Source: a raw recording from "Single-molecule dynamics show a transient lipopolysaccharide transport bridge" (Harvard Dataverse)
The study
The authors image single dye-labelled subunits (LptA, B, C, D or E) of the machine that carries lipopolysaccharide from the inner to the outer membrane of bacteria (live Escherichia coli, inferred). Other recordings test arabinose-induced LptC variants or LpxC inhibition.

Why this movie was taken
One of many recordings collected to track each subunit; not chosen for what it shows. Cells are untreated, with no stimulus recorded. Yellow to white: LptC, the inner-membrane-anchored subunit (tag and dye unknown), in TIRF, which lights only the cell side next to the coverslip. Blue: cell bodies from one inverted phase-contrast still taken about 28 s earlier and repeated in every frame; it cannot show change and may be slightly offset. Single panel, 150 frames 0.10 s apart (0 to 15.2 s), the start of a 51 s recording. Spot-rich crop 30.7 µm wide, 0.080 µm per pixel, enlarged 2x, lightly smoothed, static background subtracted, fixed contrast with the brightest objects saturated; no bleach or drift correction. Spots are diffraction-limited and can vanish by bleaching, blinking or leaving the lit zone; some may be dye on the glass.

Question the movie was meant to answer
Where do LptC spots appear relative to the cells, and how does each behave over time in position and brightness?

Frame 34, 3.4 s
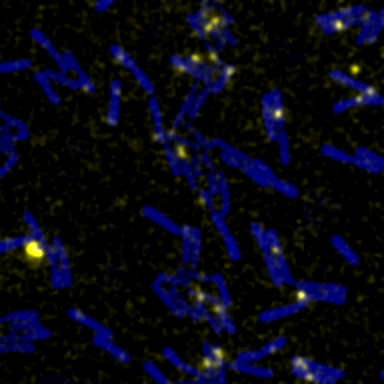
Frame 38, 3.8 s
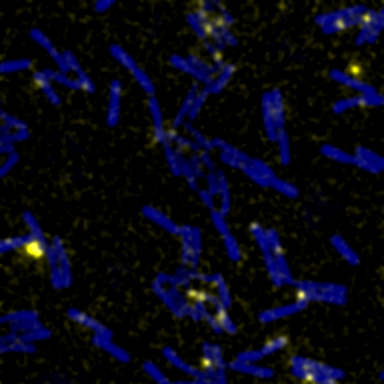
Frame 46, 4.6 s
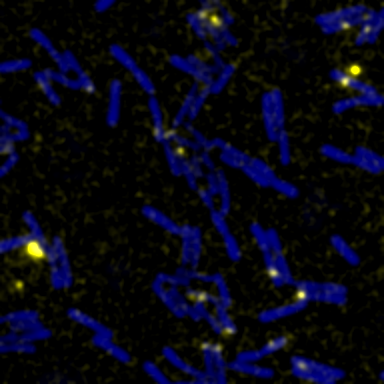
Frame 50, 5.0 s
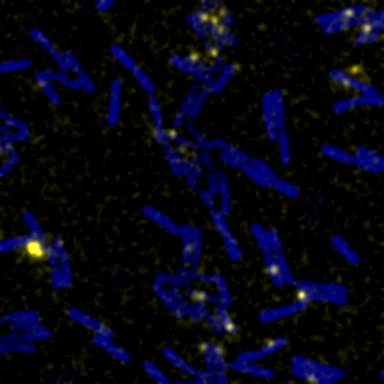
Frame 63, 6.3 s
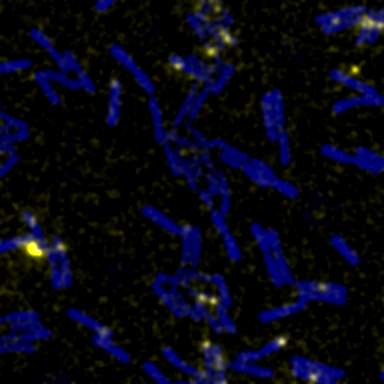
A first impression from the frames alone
One mid-cell site shows LptC again and again over 11 s, with dark gaps of up to about 3 s. Seen in frames: a spot lies at nearly the same mid-cell place at 3.4 to 3.8, 5.6, 7.2 to 7.3, faintly 8.4 to 8.7, 9.5 to 10.8 and 14.3 s. By eye from the sheets the visits fall within about 0.3 µm. The site looks empty between them, for example 4.3 to 5.2, 7.8 to 8.2 and 11.1 to 13.9 s. The notes treated these as separate short candidates and did not link them. It is not at a pole, so hidden motion around a cap does not explain it. Inference: the site may be a fixed outer-membrane docking place (LptD/E, perhaps with LptA attached) that captures successive LptC molecules. The main rival is one immobile LptC or stuck dye with long dark states.

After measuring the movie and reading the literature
LptC keeps returning to one cell end
In one bacterium the transport protein LptC lights up about nine times in 15 seconds at the same narrowed spot near a cell end, but it keeps moving while there, many other places in the movie are revisited too, and why it gathers there is not known.

Tests that could not be run come first: no second colour marks an outer-membrane partner, the full 51 s is not available, and one dye cannot tell whether visits are by different molecules. The dock is therefore untested directly. The simple diffusion account also has results against it.

What is seen: in one cell, LptC returns to one place in nine visits over 15 s, with a spread of about 0.13 µm and dark gaps up to 3.1 s. Two fixed spots stay put to 0.03 µm, so drift is not the cause.

Two premises of the first reading fail. The place is not plain mid-cell: it lies 0.36 µm from a dip in phase signal where the outline narrows, at a constriction or cell end. And the spots are not still. They move about ten times as much as a stuck spot, and all five linked tracks move more over three frames than the median track in the LptE movie, where a docked molecule should sit. Spots appear nearby shortly before a visit, and two are present at once at frame 79.

Revisiting is common: 79 in-cell places have six or more visits in this movie, and 45, 78 and 26 in three other LptC movies. Among 36 comparable sites here, 11% have nine or more visits, so this one is towards the busy end but not unique.

Why LptC gathers here is open. Flat-cell diffusion with blinking gives both the concentration and the visit count in 0 of 610 simulated cells. A tilted cell gives the concentration but nine visits in only 0 to 24%, and it predicts dim spots up-cell that are not dim. Motion at the site is also slower than in the pool. These favour some local retention. But the visit counts in the simulations are uncalibrated, the neighbouring cell may contribute spots, and the site was chosen after the fact. Across four LptC movies 18 of 51 phase dips exceed their flanks, which gives no support for a general rule, although that search missed the target itself.

Projection matters: a curved cell end seen from below, in a thin lit layer, compresses motion and can make molecules vanish, so part of the clustering and the gaps may come from it. The 0.1 s exposure and smoothing reduce apparent motion. Contrast and background handling would not create the visits.

Verdict: the recurrence is real, the dock is not supported, and the cause is undecided between ordinary diffusion and local retention. The nearest paper opened is PMC5147803, on confined TonB diffusion; PMC11898776 reports LPS insertion at septa. The source paper was unreadable.

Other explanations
1. Local retention or slowing at the constriction or end cap, no fixed dock: about 30%. For: position, slower motion, failed flat-cell null and failed brightness prediction of tilt. Against: no general enrichment at phase dips (18 of 51), although that automatic search did not pick up this site's own dip, so the negative is weak; one site only.
2. Fixed outer-membrane dock (LptD/E) capturing successive LptC: about 10%. For: recurrence, slowing. Against: spots slide about 0.5 µm across the site within frames 31-42 and move more than LptE. No two-colour test can be run.
3. One mobile confined molecule with long dark states: about 6%. Against: two spots at frame 79; not excluded for individual visits.
4. Stuck dye or an immobile LptC that blinks: about 3%. Against: motion far above both fixed controls.
5. Drift, splice or display artefact: under 1%. Two fixed spots hold to 0.03 µm.

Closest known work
PMC5147803 (opened, passages read), nearest: single TonB and FepA in live E. coli show confined diffusion, TonB within about 0.27 µm radius, with membrane curvature and exposure modelled. Same: confined inner-membrane protein on this scale. Differs: TonB, not LptC; the passages read describe no revisited site.
PMC11898776 (opened, passages read): new LPS appears at dispersed sites and at the septum, not old poles; LptD is around the whole periphery, and the authors say outer-membrane docking points are not limiting. Same: Lpt activity at septa. Differs: bulk labelling, no single LptC.
PMC10842706 (source): tried, not open.
Left as new: only one example of LptC returning to one narrowed cell end, cause unknown.

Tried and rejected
Tilt as the established cause: withdrawn, because up-cell spots are not dimmer. Axial profile of isolated cells: 1 to 7 cells per LptC movie, no pole preference. First tilt simulation: mean 2-5 visits against 9 seen. Phase-dip test: dip count above flank in 6/24, 3/9, 6/11 and 3/7, p 0.10 to 1.0; its search missed the target dip, so it fails its positive control. Not run: full 51 s recording, two-colour marker, second dye (data not available). LptA and LptE revisits were not separated from blinking.

